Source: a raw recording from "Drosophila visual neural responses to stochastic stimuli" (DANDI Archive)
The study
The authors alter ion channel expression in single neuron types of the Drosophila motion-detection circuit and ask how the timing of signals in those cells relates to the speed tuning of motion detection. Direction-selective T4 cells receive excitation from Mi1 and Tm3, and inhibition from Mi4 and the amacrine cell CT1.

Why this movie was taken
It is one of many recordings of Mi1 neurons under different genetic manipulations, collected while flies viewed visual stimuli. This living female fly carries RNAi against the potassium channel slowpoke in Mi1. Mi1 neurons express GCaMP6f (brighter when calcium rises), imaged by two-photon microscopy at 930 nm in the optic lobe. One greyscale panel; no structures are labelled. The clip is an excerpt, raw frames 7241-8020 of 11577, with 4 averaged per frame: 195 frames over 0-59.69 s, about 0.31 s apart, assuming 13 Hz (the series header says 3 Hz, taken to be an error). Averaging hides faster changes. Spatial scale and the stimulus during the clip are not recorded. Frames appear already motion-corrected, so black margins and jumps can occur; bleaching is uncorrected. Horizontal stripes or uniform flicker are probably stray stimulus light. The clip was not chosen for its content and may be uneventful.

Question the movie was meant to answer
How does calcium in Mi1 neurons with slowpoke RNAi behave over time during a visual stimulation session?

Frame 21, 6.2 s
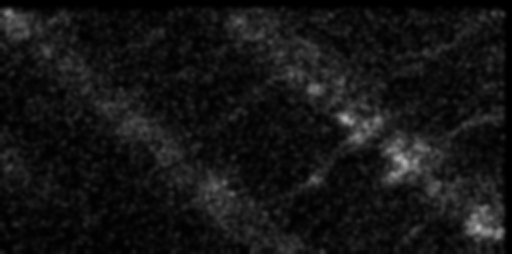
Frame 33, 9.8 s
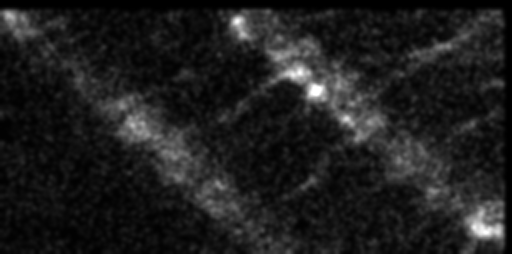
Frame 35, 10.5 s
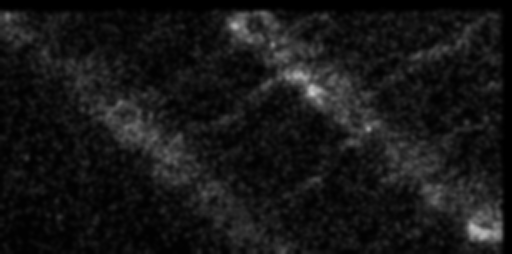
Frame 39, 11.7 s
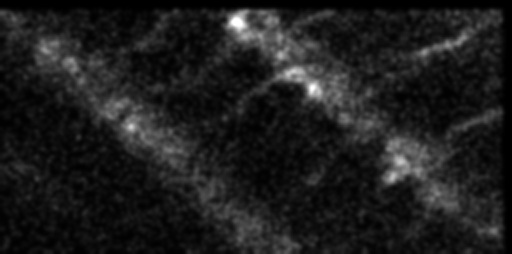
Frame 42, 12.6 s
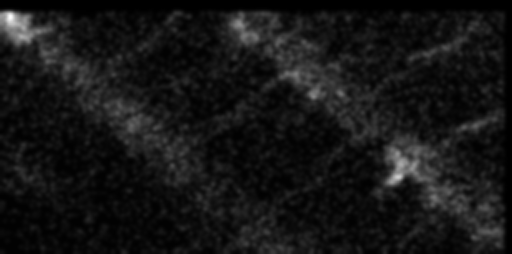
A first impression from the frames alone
One Mi1 patch beats at about 1.2 s for most of the clip while no other column does. Seen: these arbors flare and fall repeatedly, for example at 5.2, 6.5, 7.7 and 8.9 s, at 16.0, 17.2, 18.5 and 19.7 s, and at 45.8, 47.1, 48.3 and 49.5 s. Other columns and dark tissue show no comparable beat. Known: Mi1 is usually described as a graded visual neuron, and calcium-activated potassium channels shape membrane oscillations in other neurons. Inference: the cause could be local periodic light, an oscillation exposed by losing slowpoke, input from a rhythmic partner, or rhythmic tissue motion moving this corner through focus or across the crop edge. The beat is close to four averaged frames, so a faster rhythm folded down by averaging must also be excluded.

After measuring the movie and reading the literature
One column of Mi1 fly neurons beats rhythmically
In one of six flies, a single small cluster of visual nerve-cell branches brightened and dimmed about every 1.2 seconds for most of a minute and its nearest neighbours followed weakly, but the movie cannot show whether the cells made the rhythm themselves or were driven by something the eye saw.

The tests that would settle the cause could not be run: no stimulus log, no dark period, no second colour, no control-RNAi fly. The repeat that could be sought failed, 0 of 2 other slowpoke-RNAi flies and 0 of 5 movies in all. What follows concerns one patch in one fly.

Mi1 cells are graded neurons that repeat along the fly medulla, one per visual column. Here most columns fluctuate irregularly, with a shared slow component near 0.1 Hz also seen in four of the five other flies. The column at the image corner does something else. Its arbor and attached process brighten and dim about every 1.2 s, 47 peaks in a minute, with 63% of variance between 0.7 and 0.95 Hz against 1-9% in distant labelled regions. It can be followed by eye. Three of 47 tissue blocks here carry such a line, all at this corner; none of 249 in the other movies does.

The usual artefacts do not fit. The surrounding tissue neither shifts nor changes sharpness with the beat, and the patch keeps its outline and centre while its intensity changes about threefold. Movement in depth of this patch alone remains possible. Folding of a faster rhythm by four-frame averaging would need an implausibly large raw modulation (with an inference from indicator speed).

The first reader's claim that no other column beats was too strong. The next three neighbours follow at roughly 6-36% of the patch's amplitude, against 1-5% in nearby dark tissue. That gradient could be weak coupling between columns, or a local light source blurred over several.

This is the central uncertainty. The beat wanders in phase by 0.12 cycle, more than a fixed-frequency signal with realistic noise (median 0.035; matched in 0.9% of trials), so simple computer-timed flicker is unlikely. A leg, the proboscis, or the retina moving could wander too, and spontaneous retinal movements that activate fly visual neurons are documented. An impression that the beat pauses when the rest of the field is active did not survive testing.

Nothing ties the rhythm to slowpoke; one column in one of three knockdown flies cannot. The source paper could not be opened and its abstract mentions no rhythm. The nearest known result is a 0.2-1 Hz calcium rhythm in fly sleep neurons; slowpoke loss also alters larval motor bursting. I found no report of a slow Mi1 rhythm. The signal is solid; its cause is open.

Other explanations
1. Local periodic visual drive (about 35%): the fly's own leg or proboscis, a screen edge, or retinal movement across a static edge, seen by those few columns. For: smooth gain fall-off along neighbours; Drosophila retinas move spontaneously and this activates visual neurons. Against: computer-timed fixed flicker is disfavoured by phase wander. The passages read in a check describe no regular 0.8 Hz retinal rhythm.

2. Tissue motion or focus change (about 5%). Against: shifts and other structures' sharpness do not follow the beat. Local axial motion of this patch alone is untested.

3. Registration or crop-edge effect (under 2%). Against: beating extends at least 60 px in from the edge, with no relation to shifts.

4. Stray stimulus light (about 1%). Against: it would form rows or whole-frame flicker; the beat follows cell shape.

5. Averaging, projection or excerpting. No projection is described; it is a single plane. Four-frame averaging could fold 2.4, 4.1 or 5.7 Hz to this rate, but a raw sinusoid of 1.7 to 3.0 times the mean would be needed, more than GCaMP6f should give (inference); under 3%. Rates above 6.5 Hz cannot be tested here. The one-minute excerpt means persistence is unknown, and if the series header's 3 Hz were right the period would be about 5 s; a check reports about 13 Hz for the same laboratory's Mi1 imaging.

6. Slowpoke-specific oscillation: sub-case of the best explanation; absent in 2 of 2 other knockdown clips.

7. Surround inhibition pausing an oscillator: suggestive only. Envelope against bright spot r -0.49, p 0.06; six other regions p 0.26-0.67; several comparisons.

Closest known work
Nearest: PMC13724273 (opened in passages): GCaMP6f rhythms at 0.2-1 Hz in Drosophila sleep-control dFBNs, with pacemaker-like single cells and two inhibitory half-centres. Same: indicator, species, frequency range, few cells rhythmic. Different: central brain, bilateral sleep circuit, no slowpoke manipulation in the passages read. What is left as new: a similar slow rhythm in one visual (Mi1) column, n = 1.

PMC3628981 (opened in passages): slo mutation or motor-neuron slo RNAi shortens larval crawling cycles. Same: slo loss alters rhythm. Different: motor system with an existing rhythm, cycles of many seconds.

PMC3240320 (opened): model and preliminary larval data on BK/Slo shaping motor bursting. Different cells.

PMC2776494 (opened in passages): BK loss in mouse cerebellum produces an about 15 Hz rhythm. Spiking vertebrate cells, far faster.

PMC10103069 (opened in passages): Drosophila retinal muscles move the retina spontaneously and activate visual neurons; basis of the main rival.

PMC6823504 (opened in passages): same laboratory, Mi1 voltage imaged at about 13 Hz under a 120 Hz binary stimulus; supports the frame rate; no such rhythm in the passages read.

PMC13211874 and PMC8891015 (opened in passages): Mi1 calcium and voltage responses; looking for oscillation words returned no Mi1 rhythm passage.

PMC7655108 (opened in passages): channel localisation in motion-vision cells; slowpoke terms returned no passage.

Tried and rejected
Motion, edge and saturation: tested, not supported; focus change of the whole plane: not supported. Scatter as the main source of neighbour beating: off-band dark points reach only 0.01-0.05 gain, against 0.06-0.36 in the first three neighbours, though the fourth (0.02-0.09) overlaps them. A 10-s cycle gating the beat: apparent by eye, not significant for the whole field (circular shift p 0.37; phase-randomised p 0.28-0.37), marginal for one spot. Frozen 10-s repeats: patch correlation at lags of 31-34 frames only follows its own period. The first phase control left out noise inside the beat band and made the contrast look too strong (0.017); a check replaces it. The 1.57 Hz line in the eagDN movie is near the sampling limit and was not pursued. A first shift measurement failed on a library argument and was redone.

